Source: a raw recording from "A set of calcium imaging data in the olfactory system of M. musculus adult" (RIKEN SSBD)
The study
In vivo two-photon GCaMP imaging of sensory neuron cell bodies, their axon terminals in olfactory bulb glomeruli, and mitral/tufted cells in adult mice. The collection was made to compare activity during nasal airflow (natural breathing, artificial sniffing or continuous flow) and during odors at several dilutions.

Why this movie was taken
It is one odor recording of many, not chosen for what it shows. A living, tracheotomized mouse; GCaMP3 (brighter when calcium rises) in mitral/tufted cells, probably their dendrites in glomeruli (inferred). Odor: phenethylamine 1:1000 (from the file name). Artificial sniffing, one cycle per 0.6 s (inferred). Stimulus times are not recorded; odor onset near 55 s is inferred from other trials of the series, offset unknown. Both panels show the same 509 x 509 µm field. Left: fluorescence, gray. Right: dF/F against the 48-53 s mean; black no change, red +30%, yellow +80%, white +150% or more, blue -25%, cyan -50%. 88 frames, 0.429 s apart, 3-frame running mean, 39.9-77.3 s of an 81 s recording. No motion or bleaching correction; sniffs are not resolved, and flicker or banding may be aliasing.

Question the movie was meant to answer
Does mitral/tufted cell fluorescence change around the presumed odor period and, if so, where, when and in which direction?

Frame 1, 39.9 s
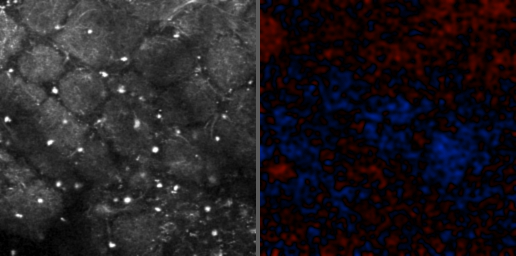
The apical dendrites of mitral and tufted cells, the bulb's output neurons, fill the glomeruli here, seen as rounded patches of fine, textured GCaMP3 fluorescence roughly 80-130 µm across, separated by darker seams where periglomerular cell bodies and passing processes probably lie. In other work, each glomerulus gathers axons from sensory neurons sharing one receptor; their glutamate release depolarizes these tufts and admits calcium, while local interneurons restrain the response. Airflow alone can also drive sensory neurons, so each artificial sniff may deliver a rhythmic input before any odor arrives. Phenethylamine, a volatile amine, is known to engage trace amine-associated receptors, especially the sensitive TAAR4, whose glomeruli lie in the dorsal bulb; whether any are in this field is unknown. The experiment will ask which tufts the odor excites or suppresses on top of the airflow rhythm.

About 15 s before presumed odor onset, the tufts sit near resting calcium: most differ only weakly from their 48-53 s level, and no glomerulus stands out as strongly active. One cluster of tufts is modestly dimmer, perhaps reflecting fluctuating ongoing activity, but the broad bands crossing glomerular borders more likely reflect sniff aliasing or slight movement. The compact bright spots remain unidentified.

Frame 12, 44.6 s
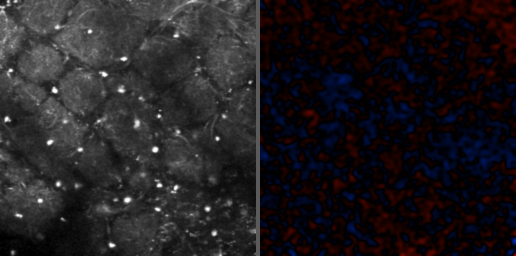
The mitral and tufted cell tufts remain in their pre-odor state, with calcium wandering weakly around baseline and no sustained activation or suppression. The cluster that was dimmer at 39.9 s largely recovers within about a second and dips again only briefly, so it was not under steady inhibition. Another patch, near the passing fibers, dips by up to about 8% for roughly two seconds from 42.0 s and is back near baseline by 44.6 s, while a neighboring glomerulus is slightly raised over part of the same period.

Some of these swings are about the size of one glomerulus. In other work, tufts sharing a glomerulus are coupled by gap junctions, glutamate spillover and bursting external tufted cells, so ongoing activity could make them rise and fall together. That is probable rather than proven here: the fiber-side dip is several times the variation of a quiet glomerulus elsewhere in the field, but uneven sampling of airflow-driven input could also produce it. Any odor response must exceed this variability and persist.

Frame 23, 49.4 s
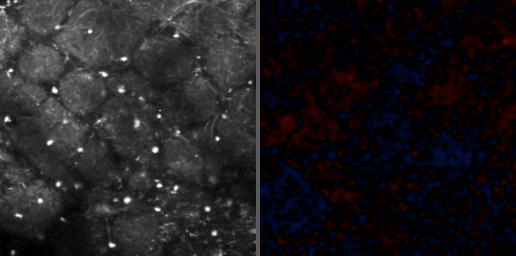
The mitral and tufted cells are still in their pre-odor state, with no glomerulus holding a sustained rise or fall. Some of the weak swings now follow glomerular outlines more convincingly. Two neighboring round tufts are slightly dim around 46.8-47.6 s and lose that dip by 49.4 s. A rounded glomerulus near the passing fibers is faintly raised as a whole at 48.5 s, then falls back within about a second, when an adjacent one is slightly raised. A small patch between larger glomeruli stays up from 45.5 to 46.8 s.

This modestly strengthens the earlier guess that tufts sharing a glomerulus fluctuate together, since slight movement should change edges more than whole interiors. Airflow-driven input sampled unevenly across sniffs could still produce it, and the swings are small, within about 6%. From 48 s the tufts are compared with a mean that includes these very frames, so calm there is partly built in.

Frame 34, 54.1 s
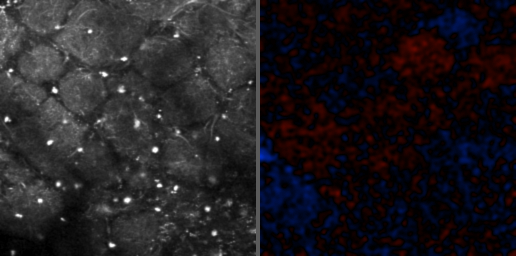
The mitral and tufted cells leave the calm reference period with glomerulus-sized swings of opposite sign, though no sustained odor response is established. Around 53.2 s the tufts of one round glomerulus rise weakly as a unit, and they are back near baseline by 54.1 s. By then a darker glomerulus beside the passing fibers is raised across its interior, while the large glomerulus at the lower left is dim throughout.

Two patches, one by the fibers and one at the left edge, are already dim at 53.2 s and are about 5-8% below baseline at 54.1 s. They could be real suppression, perhaps through periglomerular or short-axon cell inhibition, or reduced airflow-driven input. The fiber-side patch, however, dipped at least as far at 42-44 s and recovered, which favors ongoing fluctuation or uneven sampling of sniffs over early odor arrival, though onset is only inferred.

The sharper glomerular outlines support shared tuft activity over movement. Whether these signs persist past 55 s will be the test.

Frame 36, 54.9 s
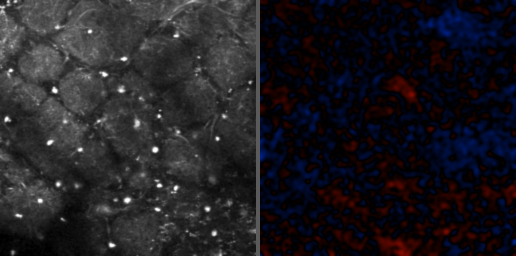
The mitral and tufted cell tufts are still fluctuating, with no strong odor response as presumed onset approaches. The glomerulus beside the passing fibers loses most of its weak rise by 54.5 s and is near baseline by 54.9 s. The large lower-left glomerulus recovers from most of its dip over the same period. Such brief reversals favor changing input or uneven sniff sampling over lasting excitation or inhibition.

Of the two suppression candidates, the left-edge patch fades. The one by the fibers has stayed dim since 53.2 s, deepest near 54.5 s, and the tissue farther down the right side is also dim throughout this interval. If neural, this could reflect interneuron inhibition or weaker airflow-driven input, but slow drift in focus remains possible.

At 54.9 s a small wedge between larger glomeruli rises, as does part of the lowest glomerulus within a broader weak rise there. The wedge could be a small glomerulus or periglomerular processes. Each must last beyond this single time point to suggest odor-driven calcium entry.

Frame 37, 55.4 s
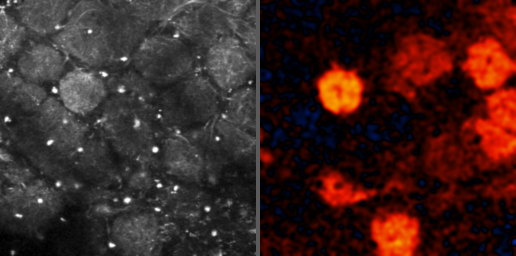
The mitral and tufted cells now respond: within one 0.43 s step, several glomeruli gain calcium across their whole tufts, far beyond the earlier swings. The round central-left glomerulus leads at roughly +50-60%, the lowest and upper-right ones follow closely, two adjoining right-edge territories and an irregular patch above the lowest rise less, and the darker glomerulus near the fibers rises only weakly. Many neighbors barely change.

The timing matches presumed odor arrival. Phenethylamine probably activates several receptor types, whose sensory axons release glutamate onto these tufts; receptor tuning would explain the selective, graded pattern. Running averaging probably understates the rise and blurs its onset.

The fiber-side dip disappears and the right-side dimness becomes weakly positive, so neither was lasting inhibition. No convincing suppression appears. At least one compact bright spot stays flat beside active tufts, suggesting stable or autofluorescent material rather than responsive dendrite.

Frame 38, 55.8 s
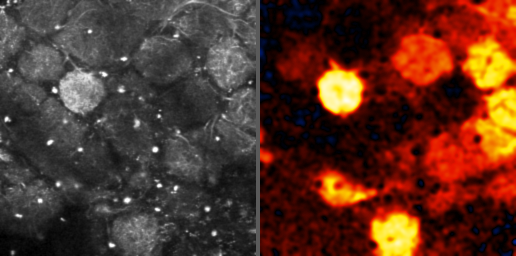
The mitral and tufted cells deepen the response, with the fluorescence gain roughly doubling in the strongest tufts within one step and the earlier ranking largely preserved. The central-left glomerulus exceeds +100% and the lowest one is close behind at about +95%. The upper-right and right-edge ones reach about +65-80%, and the patch above the lowest about +60%. Because the running average spreads an abrupt onset over several frames, this apparent ramp may partly be an already completed jump.

Recruitment also broadens. The darker glomerulus near the fibers now rises across its whole tuft to about +40%, and tissue beside the right-edge pair, barely active before, reaches about +30%. Weaker sensory input, perhaps from less sensitive receptors, could explain these, as could lateral excitation or out-of-focus signal. The dark glomerulus wedged among them stays near baseline, which argues against indiscriminate spread.

No clear suppression appears. Two compact bright spots remain flat within rising tissue, strengthening the earlier view that they are not responsive dendrite.

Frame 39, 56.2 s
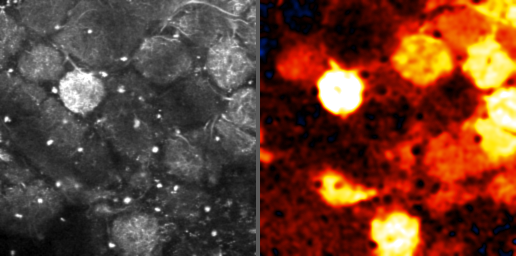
The mitral and tufted cells are still gaining calcium, and one glomerulus now clearly lags the rest. The central-left tufts pass +150%, the top of the scale. Their roughly equal gains over three frames are what a three-frame mean would make of an abrupt jump, supporting that earlier caution. The lowest, right-edge and upper-right tufts reach about +100-130%, and the patch above the lowest also climbs, from about +60% to almost +90%, so calcium entry still outpaces clearance in all of them.

The glomerulus beside the passing fibers climbs from about +40% to +65%, in step with the strong ones but smaller, as weaker receptor drive would predict. The pale round glomerulus left of the strongest one is different: still flat at 55.4 s, it reaches about +30% across its interior only now. A less sensitive receptor, odor building up over sniffs, or recruitment through external tufted cells could delay it.

A thin process leaving the strongest glomerulus brightens with it, probably a dendrite or fiber belonging to that unit. Tissue just below it rises only about 10%, so the response remains selective, with no clear suppression.

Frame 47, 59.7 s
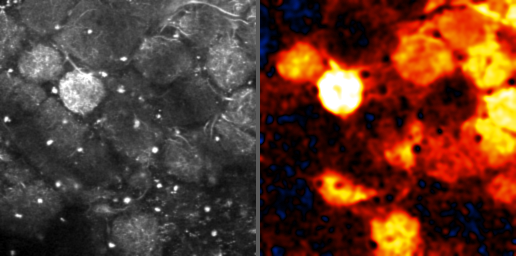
The mitral and tufted cells shift from a shared onset to a sustained response that each glomerulus shapes differently. The central-left tufts peak near 57 s, beyond the scale, and then begin to ease, losing nearly a fifth of their rise by 59.7 s although they still look saturated. Because GCaMP3 signals usually decay within about a second [PMC4630588], a response this large this late probably needs calcium entry renewed by continuing sniffs.

The pale left glomerulus keeps climbing, from about +30% to +60%, and a small irregular patch near the center reaches about +75% by 57.5 s and largely holds. The early responders go the other way. The lowest glomerulus falls from about +130% to +75%, the upper-right tufts from nearly +130% to +80%, and the fiber-side ones from +77% to +50%. The right-edge pair falls by about a quarter to a third, and the broad territory to its left peaks near 57.5 s and drops to about +30%. Receptor adaptation or periglomerular inhibition, including inhibition of sensory terminals, could cause these declines.

The dim surrounding tissue, briefly raised about 10% at 56.2 s, sinks back toward baseline without convincing suppression.

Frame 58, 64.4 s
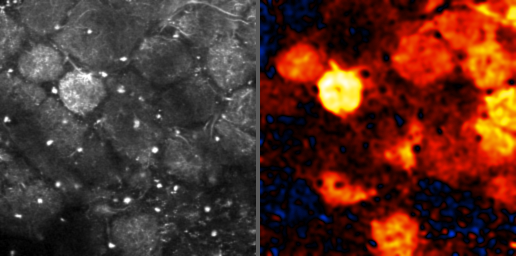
The mitral and tufted cells keep responding, but the response is slowly weakening in nearly every active glomerulus. The central-left tufts ease to roughly +110%. The upper-right and lowest tufts fall to about +50-55%, and the fiber-side one to about +33%. The pale left glomerulus, last seen climbing, also turns down, to about +45%. The lower of the right-edge pair declines less, and the small central patch barely changes.

This decline over several seconds is slower than GCaMP3's usual decay, so sniff-driven input probably continues while receptor adaptation, terminal inhibition or falling odor reduces it. In other work, adaptation over successive inhalations is common already in the glutamate reaching these dendrites [PMC8059884]. An abrupt odor offset is not evident. Bleaching is unlikely to be the main cause, because the unresponsive dark wedge stays slightly above baseline.

Tissue around the lowest glomerulus settles to about baseline by 64.4 s, with only mottled patches below it, so lateral inhibition there is not shown.

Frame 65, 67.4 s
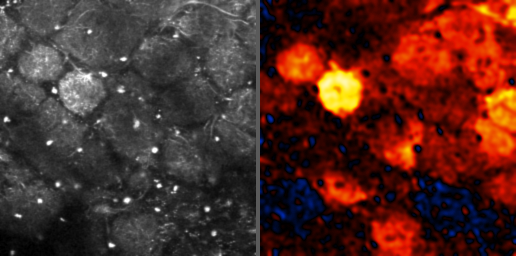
The mitral and tufted cells hold their response on a slowly falling plateau until about 67.0 s, then several glomeruli drop together within one step. The upper-right tufts sink from about +55% to +30% and the lowest from +50% to +30%; the right-edge pair, the patch above the lowest and the lower right-edge territory also fall. The central-left tufts barely ease, to just under +100%, while the pale left glomerulus and small central patch hold.

Since the pale left glomerulus lies level with the upper-right one but does not drop with it, banding alone is an unlikely cause. The step may mark the start of odor withdrawal, with weakly driven receptors losing input first and sensitive ones still firing. A weak or unevenly sampled sniff fits too; only continued decline would separate them.

The dim tissue around the lowest glomerulus rises a few percent from 65.3 s, then falls back to about baseline at 67.4 s. This reversal argues against bleaching or steady focus drift alone. Lateral inhibition is not supported either, because the tissue dims as neighboring excitation falls.

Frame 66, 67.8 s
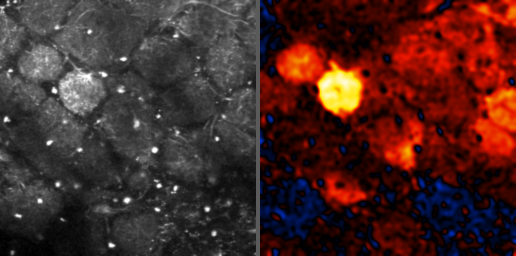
The mitral and tufted cells keep losing calcium, meeting the test I set for a real decline, but the loss is strikingly uneven. The lowest glomerulus drops from about +30% to +10%, and the lower right-edge territory nearly returns to baseline. The right-edge pair sinks to about +35-45%, while the upper-right tufts and the patch above the lowest ease further. The central-left tufts do not fall at all but rise slightly, back above +100%, and the pale left glomerulus and small central patch hold. Such fast local falls fit loss of sensory drive followed by calcium clearance, probably as odor is withdrawn.

My suggestion that weakly driven receptors lose input first now looks too simple: the lowest glomerulus once exceeded +100%, while the slow pale left one never did. Odor unbinding or local inhibition may differ between glomeruli.

The dim tissue slips just below baseline, so focus drift may add to losses near it, but the lowest glomerulus falls more than its surroundings.

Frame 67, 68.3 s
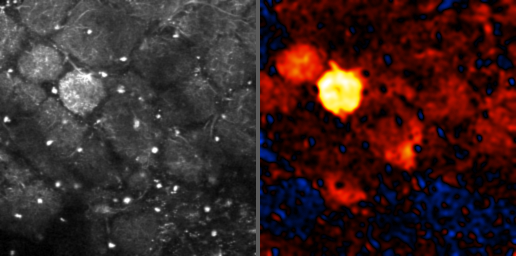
The mitral and tufted cells now split into two groups: one set of tufts almost shuts off while another stays active. The right-edge pair falls from about +40% to +16%, and the upper-right and fiber-side tufts drop to within about 10% of baseline. The lowest glomerulus loses its remaining rise. Meanwhile the central-left tufts climb a little more, to about +115%, and the pale left glomerulus, small central patch and patch above the lowest change little.

This strengthens the case for odor withdrawal over a single weak sniff. The losses seen since 67.4 s may be one abrupt shutdown spread out by the running mean, so their apparent order should not be overread. The dark wedge among the fading tufts rises slightly, to about +17%, making focus loss or bleaching an unlikely main cause.

The persisting tufts probably still receive sensory input, perhaps from residual amine in the mucus or slowly deactivating receptors; in other work, glutamate onto some glomeruli also returns slowly to baseline after odor offset [PMC8059884]. Lateral inhibition lifting as neighbors shut off could explain their small rise. Small patches below baseline in the upper-right tufts are too mottled to establish post-odor inhibition.

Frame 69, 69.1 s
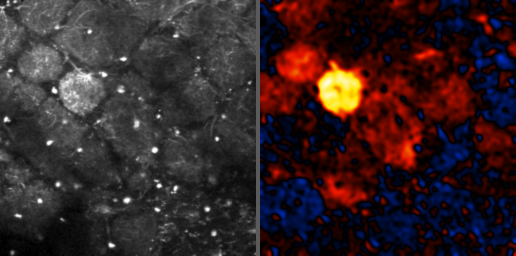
The mitral and tufted cells now pass from loss of excitation to a probable undershoot. The upper-right tufts, whose patches below baseline I called too mottled, join into a broad but shallow dip, and the upper glomerulus of the right-edge pair falls from about +16% to roughly -7%, while its partner stays weakly raised. The broad lower right territory, to the left of that pair, also sinks about 5% below baseline. All three were strongly or clearly excited earlier, and the dark wedge between them remains positive, so local suppression after excitation fits better than focus drift or bleaching.

Periglomerular inhibition, afterhyperpolarization or adapted sensory neurons responding less to airflow could each hold calcium below its pre-odor level. The lower-left glomerulus also dims across its outline, but it lies in dim tissue that has been drifting down, so its cause is less certain.

The central-left tufts remain near +100%. The pale left glomerulus and the small central patch each lose roughly a fifth of their remaining rise, beginning their own decline.

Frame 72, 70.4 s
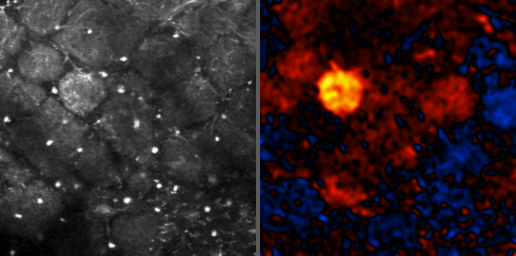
The last strongly active mitral and tufted tufts are now losing calcium, while the undershoot deepens in some glomeruli that shut off earlier. The central-left tufts slip from about +100% to +65%, more on one side than the other. The pale left glomerulus and small central patch also fade, to roughly +15-20%. This decline is slower than the earlier collapse elsewhere, consistent with sensory drive waning gradually as residual amine clears or receptors deactivate.

The upper glomerulus of the right-edge pair sinks steadily to about -12% across its rounded outline, and its partner loses its remaining rise. The lowest glomerulus also stays a few percent down within its own borders. Persistence and glomerular shape strengthen the case for post-odor suppression, though inhibition and reduced airflow-driven input remain indistinguishable. The lower-left dip lifts briefly and returns, so it is less secure.

Beside them, the dark wedge stays positive at about +18%. Release from lateral inhibition could explain this, but that is a guess.

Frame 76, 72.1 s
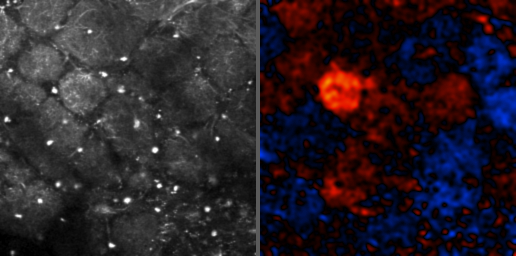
The strongest mitral and tufted tufts keep losing calcium steadily, while the undershoot spreads to more glomeruli. The central-left tufts fall from about +65% to +35%, still more slowly than GCaMP3 usually decays, so sensory drive is probably waning rather than cut off. The pale left glomerulus drops to about +8%, and the small central patch reaches baseline.

The fiber-side glomerulus, once above +70%, now slips about 3% below baseline around a thin process that stays weakly raised. The upper-right tufts dip more uniformly, to about -9%, the lower right territory deepens and widens to about -10%, and the upper right-edge glomerulus sinks to about -15%. Their persistence after excitation still fits local inhibition or adapted airflow-driven input.

Tissue below the central-left glomerulus also turns slightly negative from 71.7 s without having responded strongly, so wider inhibition, reduced airflow input or slow focus drift may contribute. The dark wedge fades to about +10%, giving no support to my guess of sustained release from inhibition.

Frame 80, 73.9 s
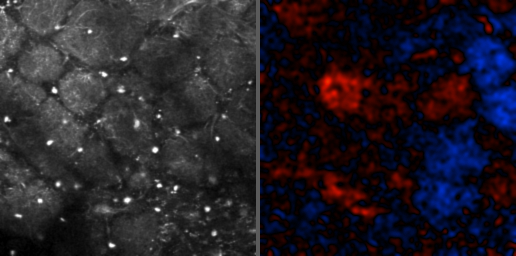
The mitral and tufted tufts that were strongly excited are splitting further: the last response fades, while post-odor suppression holds in selected glomeruli. The central-left tufts fall from about +35% to +17%, still gradually and now unevenly across their interior, so their remaining sensory drive is probably small and waning. The pale left glomerulus reaches baseline, while part of the patch above the lowest glomerulus keeps a weak rise.

The shallow dip below the central-left glomerulus, which never responded strongly, recovers to near baseline by 73.9 s, and the fiber-side dip stays slight and patchy. By contrast, the upper-right tufts deepen to about -13% within a clearer outline, and the right-edge glomerulus (-15%) and lower right territory (-10%) stay suppressed. Field-wide bleaching or drift would not readily produce this divergence, so local inhibition, afterhyperpolarization or adapted airflow-driven input remain better explanations. The dark wedge stays near +10% beside them, without further rise.

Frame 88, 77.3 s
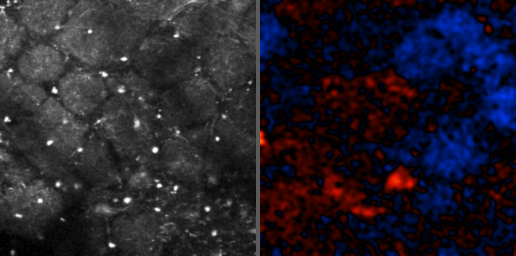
The mitral and tufted cells end the recording with the odor excitation almost spent but their calcium not yet settled at the pre-odor level. The central-left tufts fall unevenly from about +17% to +5%, with a brief partial rebound at 76.0 s, so any remaining sensory drive is small and variable.

The suppression shifts rather than simply ending. The fiber-side glomerulus, only slightly dim at 73.9 s, dips across its whole outline to about -9%, and its upper-right neighbor to about -13%. The right-edge glomerulus stays near -14%, the upper-right tufts soften slightly to -11%, and the lower part of the lower right territory recovers toward baseline. The dark wedge holds its rise until 76.0 s, then loses it.

Beside the suppressed lower right territory, a small patch steps up to about +20% at 74.3 s, holds, and reaches about +30% at the end. Late disinhibition or renewed airflow-driven input could explain it. Overall, the tufts show selective excitation from about 55 s, followed by probable suppression in several of the same glomeruli; its mechanism remains unresolved.

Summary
Mitral and tufted cells receive receptor-specific sensory input through dendritic tufts in glomeruli, where interneurons can limit their calcium. From 39.9 to 54.9 s the tufts showed only weak, brief swings of up to about 8%, some following glomerular outlines. At 55.4 s several glomeruli gained calcium together, and by 56.2 s the central-left tufts exceeded +150% while others reached about +65-130%; many neighbors changed little. Time courses then diverged. Most tufts peaked near 57 s and declined by about a fifth to nearly half by 59.7 s, while the pale left glomerulus climbed until about then; all declined further by 64.4 s except the nearly steady small central patch, probably through adaptation, inhibition or falling odor. From 67.4 to 68.7 s most right-side tufts and the lowest glomerulus lost their remaining excitation, probably because odor was withdrawn. The central-left tufts rose slightly during that collapse, stayed near +100% at 69.1 s and faded to about +5% by 77.3 s. Several previously excited glomeruli fell below baseline from 69.1 s, some remaining near -10 to -15% at the end.

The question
Largely answered. Fluorescence clearly increases in selected glomeruli from 55.4 s, matching presumed odor onset. The frames at 55.4-56.2 s show the rise, and 64.4 s shows its sustained, selective pattern. Two sister trials of the same field repeat it: the odor-period maps correlate at 0.97-0.99 between trials, onset and collapse agree within about 0.5 s, and pre-odor patterns do not repeat. This supports a stimulus lasting about 12 s. Decreases appear mainly after excitation collapses, from 69.1 to 77.3 s, in upper-right, right-edge, lower right and, latest and weakest, fiber-side glomeruli. The upper-right and right-edge dips recur at -12 to -17% in both sister trials, as does the lower right dip, so they are convincing; the fiber-side dip is less so, since tissue there also dipped before the odor. Without recorded stimulus times, resolved sniffs or an airflow-only control, odor causation remains inferred.

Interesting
1. Offset does not follow response strength. At 69.1 s the central-left tufts and weaker pale left glomerulus remained active after the strong right-edge pair had collapsed, and both sister trials show the same split. Receptors may deactivate differently, or local circuits may prolong firing; in other work, the glutamate reaching some glomeruli itself returns slowly after odor offset [PMC8059884]. The divergence is clear; its cause is not. Image sensory terminals and tufts together, with measured odor and repeated dilutions, and label TAAR4 glomeruli, since phenylethylamine is that receptor's preferred ligand [PMC9352350].

2. Some excited glomeruli undershoot. Interneuron inhibition, afterhyperpolarization or adapted airflow-driven input could explain this. In other work, suppressed tuft calcium is nearly always accompanied by reduced glutamate input [PMC8059884], which favors the last. I am fairly confident it is neural, since it repeats across trials in the same glomeruli while the dark wedge between them stays raised. Compare stopped and continued airflow, then block GABA receptors locally.

3. A small patch among larger glomeruli rises late, to about +30%, from 74.3 to 77.3 s. It also rises late in both sister trials, starting between about 71 and 74 s, so spontaneous activity is unlikely. It could be a small glomerulus released from inhibition. That it follows the odor is fairly secure, its cause is not; longer recordings and odor-free trials would test whether it is locked to offset.

